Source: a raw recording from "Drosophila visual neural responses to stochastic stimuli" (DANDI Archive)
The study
The authors alter ion channel expression in single neuron types of the fly motion-detection circuit and ask how the timing of inputs to the direction-selective T4 (light-edge) and T5 (dark-edge) cells relates to their speed tuning.

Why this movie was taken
It is one of many recordings, not chosen for what it shows. By its label (T4T5_GC6f_Tm3) it is a genetic control: Tm3 driver, no manipulation. The optic lobe of a living female fly is imaged by two-photon microscopy (930 nm); T4 and T5 express GCaMP6f, brighter when calcium rises. Left: fluorescence, fixed contrast. Right: dF/F against each pixel's 25th percentile in this clip, -100% (black) to +931% (white), so no change is dark grey. The clip covers 0 to 59.69 s; each frame averages 4 raw frames (about 0.31 s, taking 13 Hz as the rate), with 1 px smoothing. Scale unknown. Visual stimuli were used in the session, but what was shown and when is not stored. Horizontal stripes or uniform flicker are probably stray stimulus light. Stored frames appear motion-corrected; 310 raw frames were moved back, leaving black margins and jumps. Where margins come and go, the dF/F baseline may be unreliable.

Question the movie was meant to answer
Do the labelled T4/T5 cells change in calcium signal during the session, where and when, in a fly without the manipulation?

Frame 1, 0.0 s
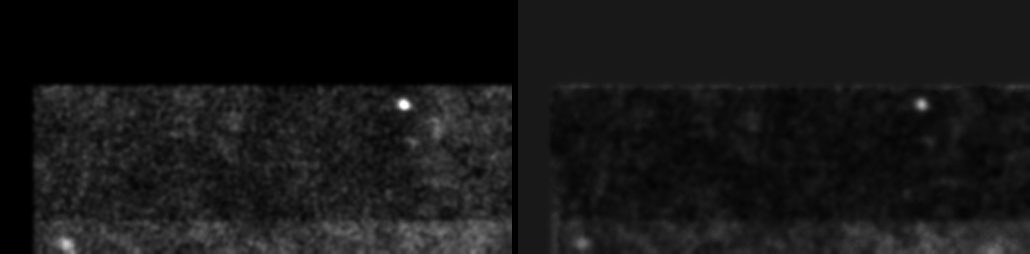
T4 and T5 neurons are the first strongly direction-selective cells in the fly's ON and OFF motion pathways. From other work, T4 dendrites in medulla layer 10 combine inputs from columnar neurons such as Mi1, Tm3, Mi4 and Mi9, while T5 dendrites in the lobula draw on Tm1, Tm2, Tm4 and Tm9 (PMC7069908). Because these inputs arrive from neighbouring points in space with different delays, motion in one direction depolarises the cell and opens voltage-gated calcium channels. Axons of both types end in the four lobula plate layers, one per direction. GCaMP6f reports that calcium, smoothed over hundreds of milliseconds. Tm3 is a fast T4 input; the study asks how altering such inputs shifts speed tuning, and this control fly leaves Tm3 intact.

At the start, the labelled processes show no convincing coordinated response: most of the neuropil is dim and mottled. One compact spot is far brighter and above baseline, perhaps an active terminal, or a bright fixed structure. Outside one brighter strip, all processes and gaps sit at about half strength with their pattern intact. The strip has a straight edge that follows no anatomical boundary, so this is most likely blank data averaged in, and the low dF/F says nothing about cell state.

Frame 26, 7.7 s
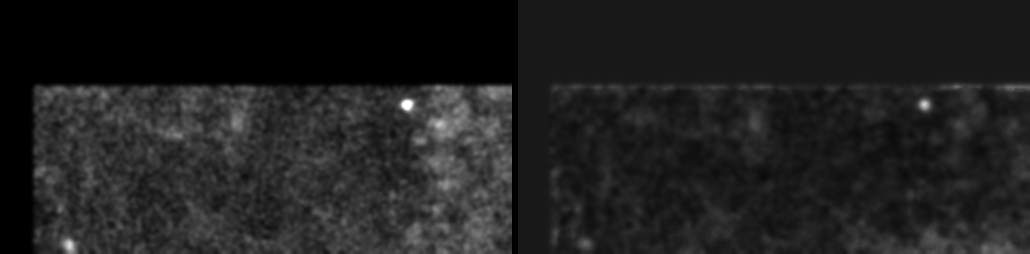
T4 and T5 show no sustained, coordinated calcium response over these eight seconds. The whole field doubles from its dim start by 0.3 s and then stays roughly level, with the sharp-edged strip gone. Calcium would not double separate processes and the dark gaps between them by the same factor, so full data simply replace the partly blank first frame.

The neuropil beside the bright spot is now easier to see as a patchy band of labelled processes. Small swellings there brighten around 2.5 to 3.7 s and fade or change shape later, and an elongated patch farther across the field is likewise clearest early on. These could be brief local calcium rises in a few terminals, but tissue moving through the focal plane would look similar.

The compact spot stays bright throughout, shifting slightly with the tissue. That favours a persistently bright structure over a briefly active terminal; its high dF/F probably owes much to motion spoiling the baseline.

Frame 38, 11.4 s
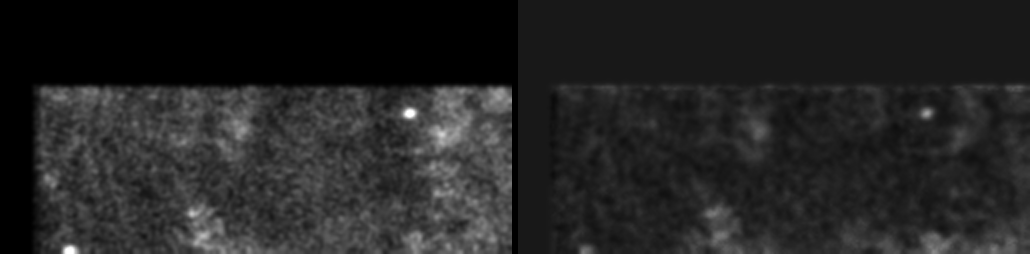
A small cluster of T4/T5 processes begins a calcium response at 11.4 s, brightening well beyond its surroundings as several adjoining swellings. Its site, in the dim neuropil between the two compact bright spots, showed at most a faint haze at 10.2 s. The tissue shifts little in plane between 10.8 and 11.4 s, too little to carry the cluster in from outside the field. A local calcium rise in a few neighbouring T4/T5 arbors is therefore likely, probably from voltage-gated calcium entry, though with one frame so far movement in depth remains possible.

From about 9.5 s a slower change precedes it: the whole field lifts, and by 11.4 s the dim gaps are up by about a fifth. Processes and gaps gain alike, so this is probably stray light from a brightening stimulus screen rather than calcium, and the elongated patch's modest rise is partly this lift. A visual stimulus such as an advancing bright edge could then be driving the cluster, though its form is a guess.

The compact spot becomes double at 8.9 and 9.5 s while the second spot also smears, then both re-form. Movement within the averaged frames explains this better than activity, supporting the view that these are persistently bright structures.

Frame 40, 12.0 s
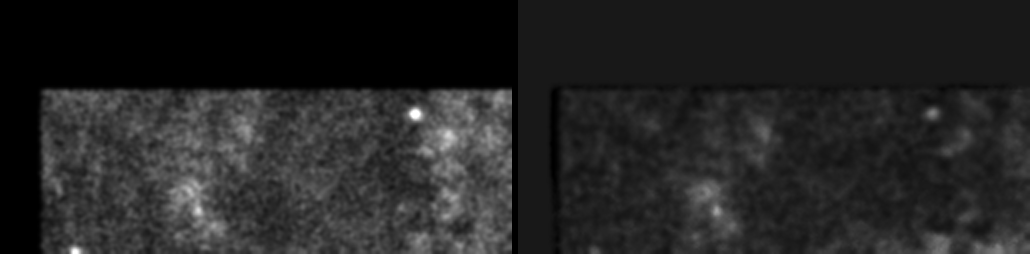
Calcium activity in the T4/T5 arbors is moving from one group of processes to the next. The first cluster peaks at 11.7 s, when adjoining swellings merge into one bright patch. By 12.0 s that part has lost most of its signal, while neighbouring arbors nearer the elongated patch remain lit or have brightened, so the active zone has advanced toward the patch's end of the field. GCaMP6f in neurites can rise and decay in a few hundred milliseconds, so brief calcium entry starting and ending slightly later in each next group of arbors fits.

Both compact spots shift only slightly, and in another direction, so simple sideways motion does not explain this. The field-wide lift seen since about 9.5 s continues, but it is small and even, quite unlike the local burst. Neighbouring arbors are retinotopically ordered, so an edge moving across the fly's view would light them in sequence; with a brightening field that is a likely cause, though the stimulus is not recorded. The spot nearest the cluster smears at 11.7 s, so a depth shift could still contribute.

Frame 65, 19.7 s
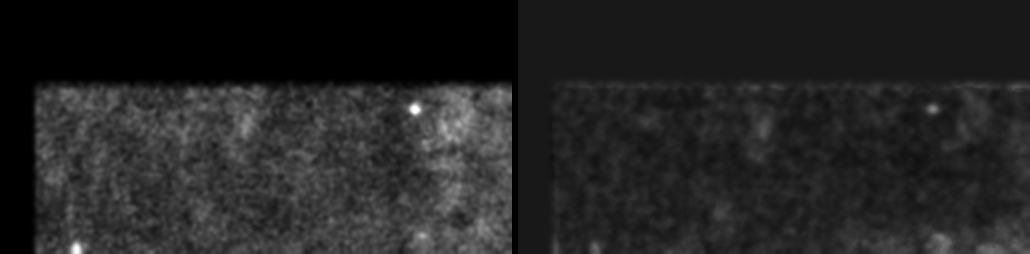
The calcium response sweeps on through a strip of T4/T5 arbors before they return to rest. By 12.3 s the first cluster is nearly dark and a very bright group of arbors has lit next to the elongated patch, on its side away from the bright spot. At 12.6 s the active zone reaches the edge of the imaged tissue, and by 12.9 s only a remnant at that edge is strong. A small process at the field's side edge brightens at 12.9 s and fades over the next second. The passage across the strip takes about 1.5 s from its first sign at 11.4 s.

The compact spots barely move and the patch itself rises little. Other control flies show a comparable response at nearly the same seconds, and in a second Tm3 control it travels the same way, so a visual stimulus, most likely a moving edge, is driving retinotopically neighbouring arbors in turn. The stray-light level has stepped up and stays raised, so this was probably a bright edge, the kind that drives T4.

From 13.5 to 19.7 s the strip stays quiet. Each group's signal falls within about a second, fitting the end of calcium entry followed by pumping and buffering, with GCaMP6f releasing its calcium. A bright screen without a moving edge thus evokes no visible response here.

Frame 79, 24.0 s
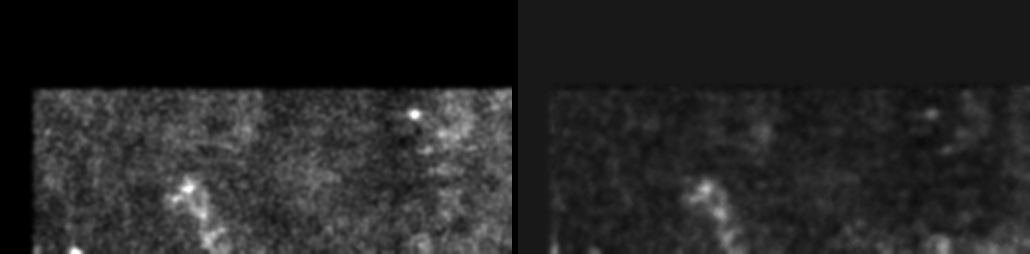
A second response starts in the T4/T5 arbors after about ten quiet seconds, at the same end of the strip as the first. At 23.4 s the neuropil there is at background; at 23.7 s two bright swellings appear near the end level with the second compact spot, and by 24.0 s a branched chain has extended from there toward the elongated patch's end. Such a rise within about 0.3 s fits voltage-gated calcium entry following depolarisation. The beaded form suggests connected neurites or touching arbors, but does not show whether this is one cell or several.

The compact spots barely shift, arguing against sideways drift. The chain lies within the tissue that lit at 11.4 to 12.0 s and advances the same way, so a repeated moving stimulus is likely; a second Tm3 control also responds near this time.

This time the field-wide level slips down from about 21 s, the opposite of the lift before the first response. Probably a dark edge is now crossing the bright screen, which would make these arbors mainly T5, though nothing in the recording names the stimulus or the cell type.

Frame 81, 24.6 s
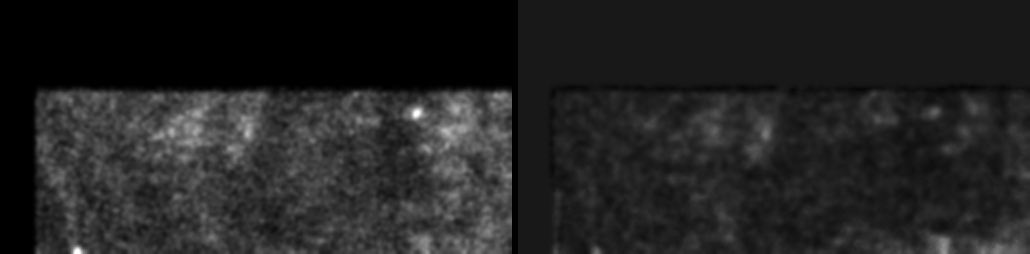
The second response moves along the strip of T4/T5 arbors as the first one did. The chain lit at 24.0 s leaves only remnants at 24.3 s, and by 24.6 s its site matches the surrounding neuropil, while a looser group of swellings beside the elongated patch brightens. The patch itself rises modestly. The compact spots smear at 24.3 s, so the tissue moved within that averaged frame, but they are back in place at 24.6 s without the chain returning, so sideways displacement does not explain the handover.

The same neighbourhood lit last in the first passage, after the same starting group and in the same order. Successive activation of retinotopically neighbouring arbors by a moving edge is now the likely explanation, with calcium entering each group briefly and then being cleared. The late group is much weaker than at 12.3 s. If this edge is dark, T5 terminals sharing the T4 layer for this direction would carry it, as known from other work (PMC5582866), and may respond less strongly at this site; that is an inference from stray light, not a separation of the two types.

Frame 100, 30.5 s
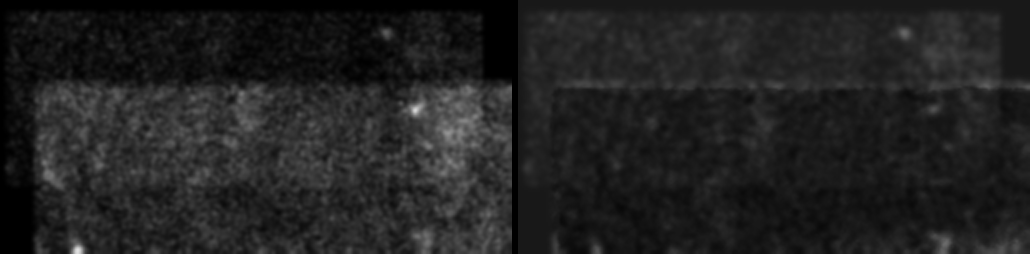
The last T4/T5 arbors of the second response return to rest within a second. The swellings beside the elongated patch, bright at 24.6 s, are still faintly lit at 24.9 s and mostly gone by 25.5 s, with no comparable recovery through 30.2 s. Both compact spots hold nearly the same position, so sideways drift cannot explain the loss. The end of calcium entry, followed by extrusion and buffering, fits best. The field-wide level also completes its fall by 25.2 s and stays low, as expected if a dark edge has finished crossing the screen. Quiet under a steady dark field, like quiet under a steady bright one, suggests these cells respond to motion rather than to light level itself.

The elongated patch remains faint, and the band beside the bright spot follows the small field-wide changes without a local burst.

At 30.5 s a fainter, displaced copy of the bright spot and its neighbouring band appears, because differently shifted raw frames were averaged. The copy carries its own field edges with it, so the registration slipped rather than the brain moving, and the apparent dF/F rise there is not new activity.

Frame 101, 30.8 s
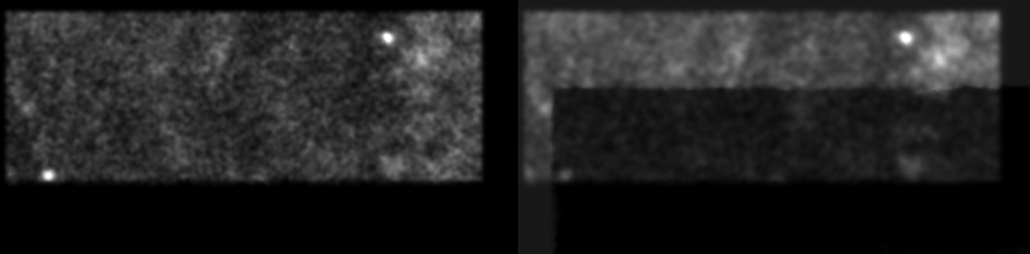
T4 and T5 show no new calcium response here. The bright spot, the second compact spot, the elongated patch and the swellings beside the bright spot keep the same arrangement after moving together, so this is one rigid displacement, not separate neurites becoming active. The strip of neuropil where both earlier responses passed holds only mottled, resting-level signal.

The spots also keep nearly the same distance from the edges of the scanned area. The tissue therefore stayed almost still under the microscope, and only the registration changed.

The apparent dF/F surge in the bright spot and neighbouring band arises because they now lie where the baseline was mostly empty margin. Fluorescence is continuous across that sharp boundary, and no arbor would respond along it.

The bright spot is rounder now, probably because the averaged frames agree. Its persistence again favours a stably bright structure, although a small calcium change could be hidden.

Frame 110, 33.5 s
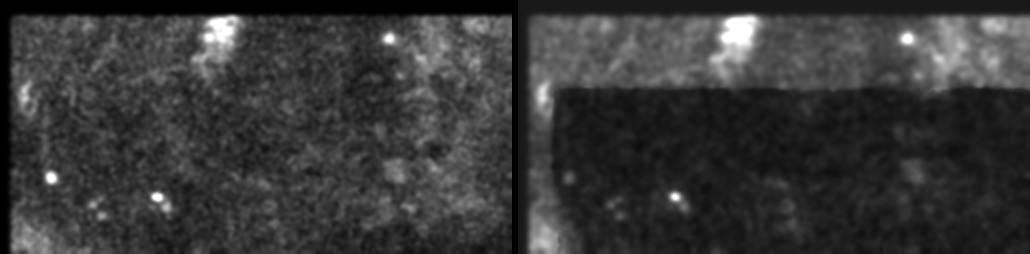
A third calcium rise begins in T4/T5 arbors, now at the opposite end of the tissue from where the first two began. The elongated patch, identified by its unchanged offset from the bright spot, is only a faint streak through 32.6 s, brightens slightly at 33.2 s, and by 33.5 s is a cluster of very bright, adjoining swellings cut off by the edge of the imaged field. The small process at the field's side edge that lit at 12.9 s lights again, peaking at 33.5 s. Both compact spots hold their places, arguing against sideways drift. Rapid voltage-gated calcium entry is likely. The dF/F baseline here was mostly empty margin, so fluorescence is the better evidence.

These arbors are not those of the earlier responses: the patch rose little when activity passed through the neighbouring strip at 12.3 and 24.6 s. A stimulus moving another way may be driving a different direction channel. The field-wide level is climbing again, so the edge is probably bright, and other control flies respond within about a second of this time.

The additional spots first seen at 31.4 s were uncovered as the margin receded. They then persist, so their appearance is not activation.

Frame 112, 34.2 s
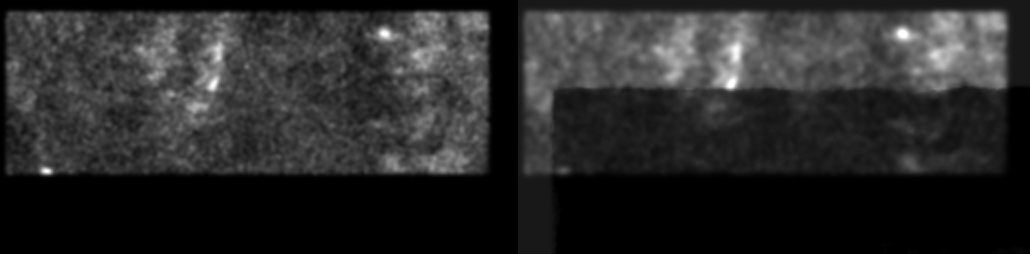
The third response is travelling through the T4/T5 arbors in the reverse direction to the first two. The elongated patch peaks at 33.8 s. By 34.2 s the part nearest the field's edge has dimmed most, while a slender process and a small swelling farther in stay well lit, so the active zone has moved inward from the edge. Arbors of the neighbouring strip, on the side away from the bright spot, brighten at 33.8 s and persist as a diffuse patch, but far less than they did at 12.3 to 12.6 s. The compact spots still in view keep their distance from the cluster and the field edge, so drift does not explain this.

Sequential calcium entry in neighbouring arbors, driven by an edge now moving the opposite way, is the likely cause. The patch responds strongly and the neighbouring strip weakly, the reverse of the first two passages. From other work, opposite directions are carried in different lobula plate layers (PMC5582866), so the two strips probably are two such layers.

The process at the field's side edge is nearly gone by 33.8 s though its site stays in view, fitting a briefer rise. The spots missing lower down were covered by the returning margin, so they did not switch off.

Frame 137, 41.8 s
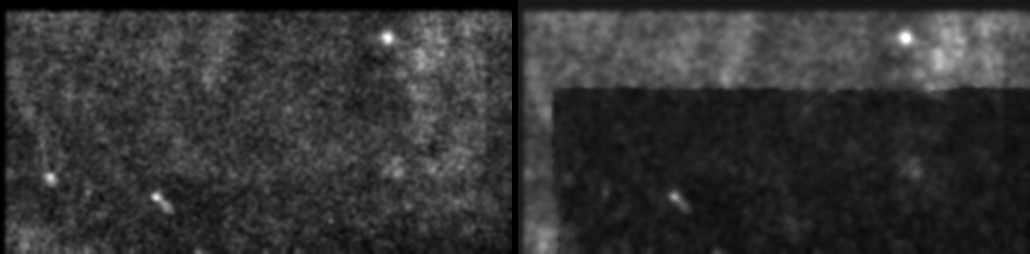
The third response finishes its passage through the T4/T5 tissue and then all is quiet. As the elongated patch fades at 34.5 s, a diffuse haze lights farther in; at 34.8 s oblique streaks lie along the neuropil leading toward the region beyond the paired compact spot, and at 35.1 to 35.4 s swellings light at that far end. They fade by about 36.3 s. The order continues the inward movement seen since 33.5 s, so these swellings are probably the last arbors reached by the same stimulus, not a separate event. The passage takes about two seconds. The paired spot barely moves, so drift does not explain it, though the margin hid part of the route at 34.2 s and was partly present at 34.8 s.

The patch settles to a dim streak with only small flickers through 41.8 s, fitting clearance of calcium after entry stops. The field-wide level stays raised throughout, as after the first response, again with no sustained activity under an apparently steady bright screen.

The paired spot stays double at a constant spacing, suggesting two adjoining, stably bright structures. One member is smeared and weaker at 41.8 s, probably from movement or a depth change. The margin hides that end at times, so activity there could have been missed.

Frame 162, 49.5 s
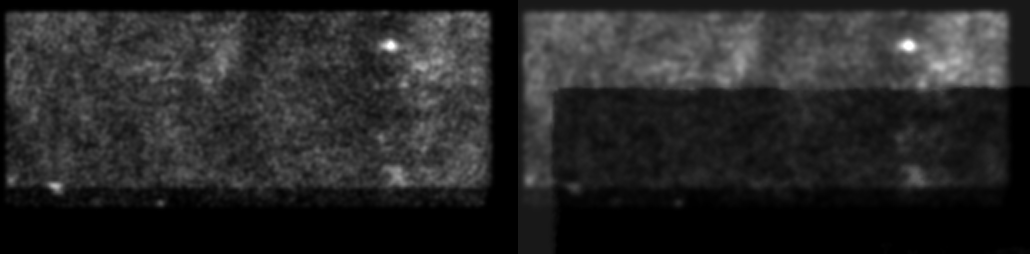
A fourth strong calcium response sweeps the T4/T5 arbors, again starting in the elongated patch. The patch is faint through 45.2 s, stands out as a wedge at the field's edge at 45.5 s, and by 45.8 to 46.2 s becomes a chain of swellings at least as bright as the third response. At 46.5 s only the inner part remains well lit, at 46.8 s a small cluster lights far inward beside the margin while the patch is dark, and by 47.1 s both are at rest. The order and most of the tissue match the third passage, and the neighbouring strip used by the first two responses rises little. The bright spot barely moves and the band beside it does not brighten, so drift or a general light change is unlikely.

Calcium entry in retinotopically neighbouring arbors, driven by an edge moving the same way as the third, fits best, and other control flies respond near this time. The field-wide level falls after about 46.5 s and is low by 48.3 s, so this edge was probably dark and the responding cells mainly T5, as may also hold for the second response. One direction would then drive the same strip through both edge polarities.

Both members of the paired spot are distinct again at 48.3 s, supporting movement rather than lost activity at 41.8 s. The margin repeatedly hides that region, so responses there could be missed.

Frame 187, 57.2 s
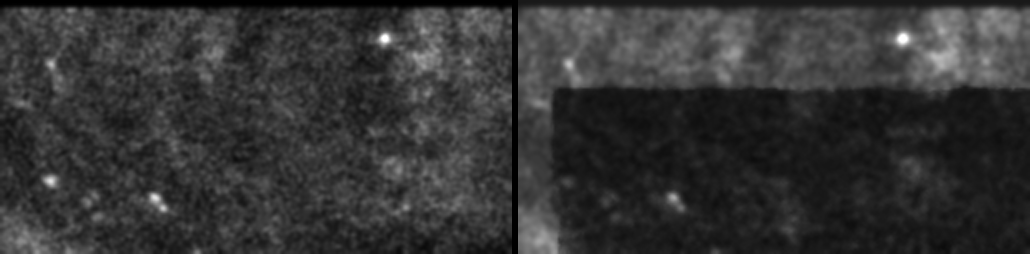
One small T4/T5 arbor switches on abruptly and stays lit, unlike the brief responses that sweep past. On the side of the field opposite the bright spot, its site is at background at 52.0 s and holds a bright compact swelling joined to a thin process at 52.3 s, more than double within one frame. It is still present, somewhat weaker, at 57.2 s, about five seconds later. The bright spot and the paired spot hardly move, and the compact spot below it does not change at onset, so sideways drift or a general focus shift is unlikely. Maintained or repeated calcium entry could explain the lasting signal; a local movement in depth bringing a bright neurite into focus remains possible. The field-wide level is low and steady, and no sweep is under way, so nothing here ties the onset to a moving edge. Fluorescence is the better evidence because the dF/F baseline was often margin.

The elongated patch stays faint, and the band beside the bright spot shows no burst, so no coordinated response is evident. This is the quiet seen after each earlier passage. The lower structures, including both members of the paired spot, were uncovered by 50.8 s as the margin receded, not activated.

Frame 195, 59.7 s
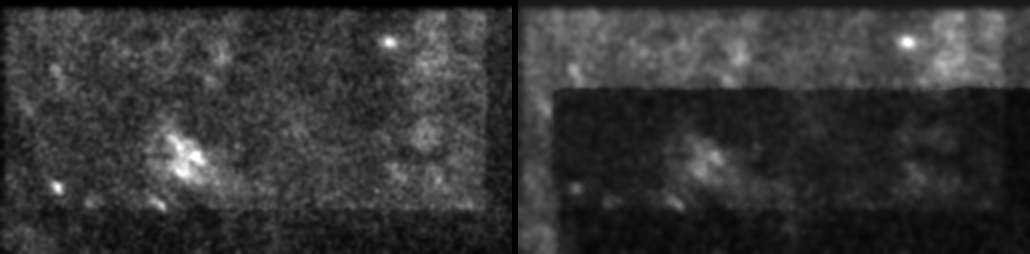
A fifth response enters the T4/T5 arbors as the recording ends, travelling the same way as the first two. The neuropil in view is at rest through 58.8 s. At 59.1 s a very bright cluster lights at the far end of the field, beyond the paired spot. By 59.4 s that cluster is weaker and an oblique band of swellings extends from it toward the strip's interior, and at 59.7 s a cluster farther along becomes far brighter, at the site where the first response began. The compact spots move much less than this and the side band shows no burst, arguing against sideways drift.

Sequential calcium entry into retinotopically neighbouring arbors fits, and a second Tm3 control shows the same path at the same moment, so a moving edge is the likely drive rather than tissue distortion or depth movement. The field-wide level has been climbing since about 57.5 s, as before the first and third responses, so the edge is probably bright and the cells mainly T4. The elongated patch, strong in the third and fourth responses, stays faint, though the clip ends before activity could reach its end of the field. The returning margin partly blanks the far end at 59.7 s, so its decay there is not well shown.

The small arbor lit since 52.3 s persists with fluctuations and does not change with the sweep.

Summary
T4 and T5 compute the direction of local motion from columnar inputs with different delays. Depolarisation opens calcium channels, and GCaMP6f reports the calcium. Here the labelled arbors stayed near rest except for five brief responses, each a band of activity passing through neighbouring arbors in one to two seconds. The first (11.4 to 12.9 s), second (23.7 to 24.9 s) and fifth (from 59.1 s, still under way at the end) moved toward the end of the field holding the elongated patch. The third (33.2 to 35.7 s) and fourth (45.5 to 46.8 s) began in that patch and moved the opposite way.

The two directions lit different tissue. The second response lay almost wholly inside the path of the first, and the fourth mostly inside that of the third, but the second and fourth shared almost nothing. A slow field-wide light level rose around the first, third and fifth responses and fell around the second and fourth, probably stray light from bright and dark edges in turn. The compact spots stayed bright and moved with the tissue, suggesting stable structures. The displacement at 30.5 s was registration slip, not physiology. One small arbor switched on at 52.3 s and stayed lit to the end, unrelated to any sweep.

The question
Largely answered. Labelled T4/T5 arbors did change in calcium signal in this unmanipulated fly, locally, briefly and in order along a strip, at about 11.4, 23.7, 33.2, 45.5 and 59.1 s. The compact spots did not move with these changes. Other control flies responded at nearly the same times, and in a second Tm3 control along the same kind of path, so a shared visual stimulus is far likelier than drift or focus. Between sweeps the cells were quiet at both light levels. The frames at 0.0 and 30.5 to 41.8 s show why dF/F alone misleads: sharp steps follow blank data and margins. The movie cannot name the stimulus, prove which responses are T4 and which T5, measure speed tuning, or show how manipulation would alter them.

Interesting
1. Opposite sweeps lit two adjacent strips, each strongly for one direction and weakly for the other. They are probably lobula plate layers with opposite preferred directions, as known from other work (PMC5582866). I am fairly confident of the split, less of the layer identity. Test it with stimulus timestamps, edges in four directions and anatomical layer markers.

2. Each strip responded once while the light level rose and once while it fell, consistent with T4 carrying bright edges and T5 dark edges in the same layer. The second response was weaker than the first, the fourth as strong as the third. Confidence in the edge polarity is moderate. Test it with separate T4 and T5 drivers.

3. A small arbor stayed lit for over seven seconds from 52.3 s, with no sweep under way. It could be lasting calcium entry in one neurite, a local focus change, or a neighbour's spontaneous activity. Confidence is low. Test it with volumetric imaging and a calcium-insensitive red marker.

